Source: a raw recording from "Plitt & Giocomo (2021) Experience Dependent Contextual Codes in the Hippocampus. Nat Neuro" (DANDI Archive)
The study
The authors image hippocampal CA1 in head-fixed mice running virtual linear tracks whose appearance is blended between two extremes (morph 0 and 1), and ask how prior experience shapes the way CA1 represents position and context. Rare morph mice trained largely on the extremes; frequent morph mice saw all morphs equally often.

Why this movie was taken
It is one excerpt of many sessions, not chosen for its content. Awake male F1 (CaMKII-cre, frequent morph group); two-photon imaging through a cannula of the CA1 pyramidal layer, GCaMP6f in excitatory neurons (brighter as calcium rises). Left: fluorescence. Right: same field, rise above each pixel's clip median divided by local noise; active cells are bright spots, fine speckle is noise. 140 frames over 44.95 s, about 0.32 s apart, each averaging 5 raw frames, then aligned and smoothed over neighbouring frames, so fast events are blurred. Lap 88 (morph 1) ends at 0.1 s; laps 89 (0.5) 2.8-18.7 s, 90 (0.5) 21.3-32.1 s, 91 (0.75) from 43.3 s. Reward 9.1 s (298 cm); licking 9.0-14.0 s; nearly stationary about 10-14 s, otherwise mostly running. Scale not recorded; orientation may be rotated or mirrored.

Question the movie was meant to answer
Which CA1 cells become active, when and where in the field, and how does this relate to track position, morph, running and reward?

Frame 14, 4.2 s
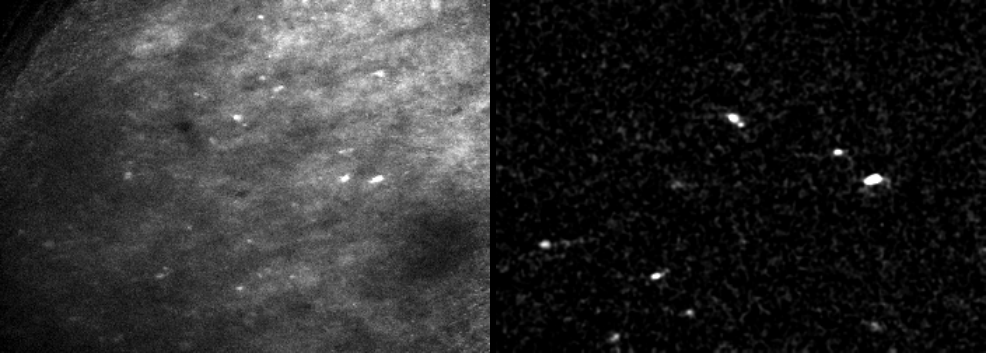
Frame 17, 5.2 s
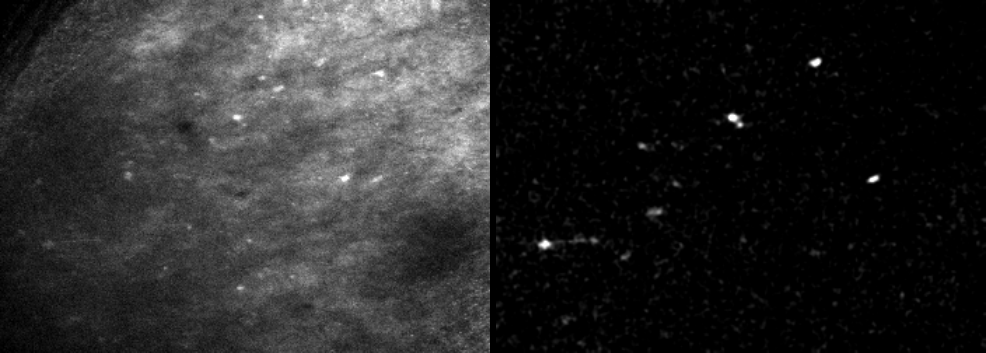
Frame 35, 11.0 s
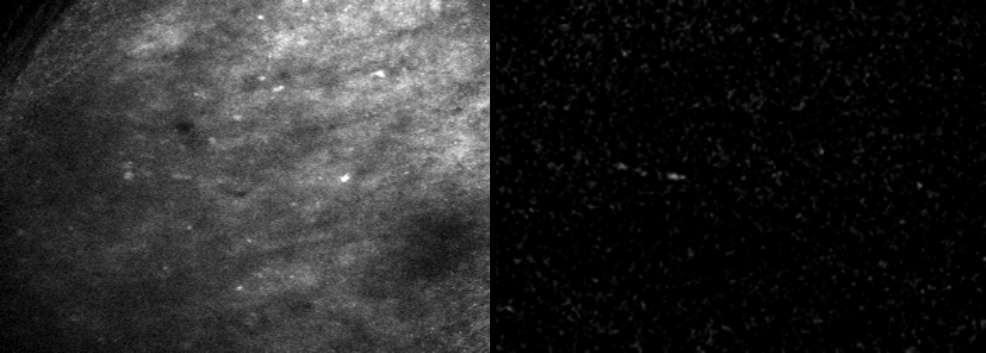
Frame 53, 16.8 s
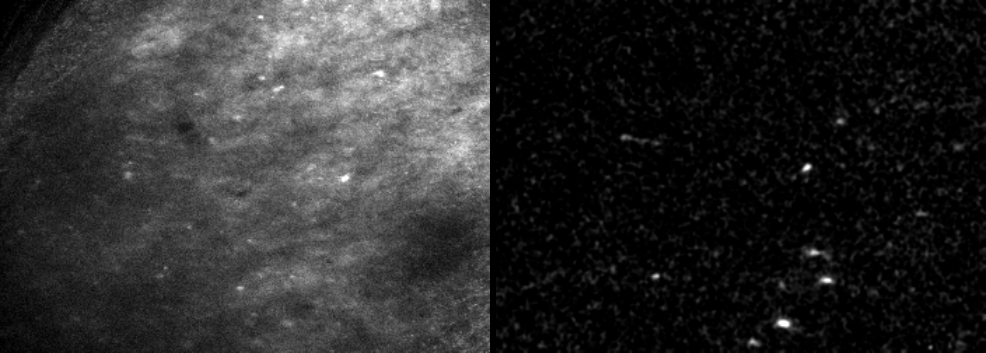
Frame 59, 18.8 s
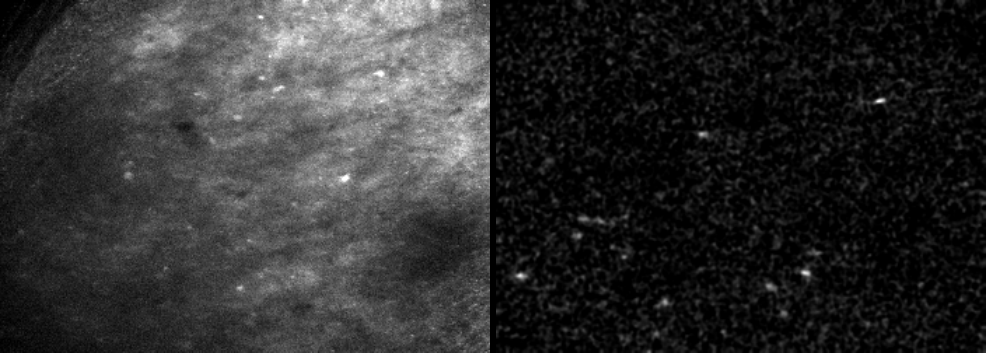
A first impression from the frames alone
Active processes point toward the middle of the field from both sides. Seen: bodies in the dim part mostly carry tails directed toward the field centre (4.2-5.2, 12.6, 13.9, 17.8, 33.3 s). Bodies in the brighter part mostly carry tails in the opposite direction, also toward the centre (3.6, 15.2, 22.0, 25.5, 33.3 s). Cells near the middle and lower edge are mixed, with exceptions such as 16.8 and 27.2 s. Established: CA1 apical and basal dendrites run roughly perpendicular to the cell layer, so in a flat layer they leave a parallel imaging plane quickly. Inference: the layer is probably curved or tilted under the cannula, so the plane cuts cells at different depths on the two sides. Dim and bright regions may then sample different radial sublayers, and apparent regional differences in coding could be sublayer differences.

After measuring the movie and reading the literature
Nerve cell branches point inward across the field
In one mouse, 29 of 37 scorable active memory-area neurons showed a lit branch pointing toward the middle of the picture, as expected if the microscope's flat slice cuts a curved sheet of cells, although the depth scan that would prove it does not exist here.

A CA1 pyramidal cell is a long object standing roughly upright in its layer. Seen from above in a thin slice it should look like a dot; a dendrite stays in focus only where the cell leans. The first reader saw that in this mouse the leaning is organised: branches beside active bodies point inward from both sides.

The test that would settle why, a z-stack, does not exist here, and the pattern is from one mouse. The pattern itself holds. I shuffled, rotated and flipped event-averaged crops and called direction without knowing position. Of 37 callable cells among 74, 29 pointed toward the field centre (p<1e-4). In the upper 70%, 26 of 29 did, 12 of 12 on the left pointing right and 8 of 11 on the right pointing left. The lower strip did not converge (3 of 8), and automatic scoring was weaker (17 of 29, p=0.016). Position, not brightness, carries the effect.

Averaging did not make the tails: in single movie frames the called side is brighter in 34 of 37 cells, and in inactive frames in 14 of 37. Each movie frame still averages five raw frames with temporal smoothing; neither has a direction in space, and alignment shifts were at most 0.7 px. The excerpt limits which cells are seen.

Could the lens do it? A second session of the same mouse shows the same tissue shifted by 148 and 84 pixels. There 19 of 24 cells point inward (p=0.0007). Main's convergence point predicts them better when moved with the tissue (cosine 0.61) than left in the frame (0.33), but the difference just includes zero (-0.01 to 0.57) and a joint refit barely separates them. Mouse F3, in the same blind batch, shows no convergence (13 of 28; 12 of 28 toward main's focus), against a fixed lens effect but also meaning no generality across mice. R4 was negative by automatic scoring (12 of 20).

A uniform tilt fits worse than a focus (0.44 against 0.76 in the upper field). I commit to a curved sheet cut by a flat plane, about 75%. Bodies are not sparser at the focus, and the lower strip is unexplained. Dome with apical trunks or bowl with basal dendrites is untested. The step to different sublayers on dim and bright sides is not supported: opposite flanks can lie at equal depth. No coding difference was measured.

Robinson et al. 2020 (PMC7754708) already report large CA1 fields crossing the curved layer. What is left is the cue, activity-lit dendrite direction. The source paper could not be opened. The value is mainly a technical caution.

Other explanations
(1) Locally disordered or implant-distorted dendrites producing a similar flow: about 10%; fits the lower strip (3/8) and F3, does not predict the ordered upper field (26/29). (2) Off-axis lens aberration: about 7%. For: frame-fixed convergence is not statistically excluded (interval -0.01 to 0.57; 20% of resamples). Against: F3 is 12/28 toward main's frame focus and 13/28 toward its own centre; tails can be thin, gapped or curved; the tail side is not brighter in inactive frames (14/37), but that control subtracts the median and so cannot see a constant halo. (3) Uniform tilt: about 5%; worse fit (above) and 12/12 against 8/11. (4) Chance or scorer selection: about 3%; blind, p<1e-4, but half of bodies uncallable. (5) Scan or detector lag: <1%; cannot point both ways. (6) Neighbouring active cells taken as tails: occurs for some cells (a check montage); should add noise, not order.

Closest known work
Nearest: PMC7754708 (Robinson et al., Cell 2020), passages and caption opened. It states that its large CA1 field recorded neurons 'across the depth of the curved CA1 cell layer'; the Figure S2E-G caption describes z-stack slices and deep/superficial maps in 3 mice. Same: flat two-photon field through a curved CA1 sheet, mixing sublayers. Left as new: only the cue, direction of dendrites lit by single-cell activity, in one mouse. 
Also opened: PMC9249394, transverse microperiscope view, parabola fitted to cell positions; different plane. PMC5321734, deep/superficial coding by electrophysiology; no imaging geometry. PMC10923542, review citing Danielson 2016 on sublayers. PMC9762703, nothing relevant in the passages. Not open: Danielson PMC4975984. Ten searches, titles and openings only, found no paper using tail direction.

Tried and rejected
First ray detector gave mutual arrows between a body and its own dendrite; replaced by merging correlated peaks. Nine strong one-sided automatic tails were 9/9 inward, but that subset was post hoc and is not relied on. Background texture axis: weakly aligned with blind-called tails in main (cos2 0.64 vs 0.57 permuted, p=0.03), p=0.05 in the second F1 session, none in F3 or R4; too weak. Gap in bodies at the focus: absent. Whole-field main focus (380,320) predicts the second session only modestly (0.41 tissue, 0.26 frame). Nearest-neighbour match across sessions 0.55 tissue vs 0.40 frame, no test done. Lower strip of the second session: 2/3 inward, too few.

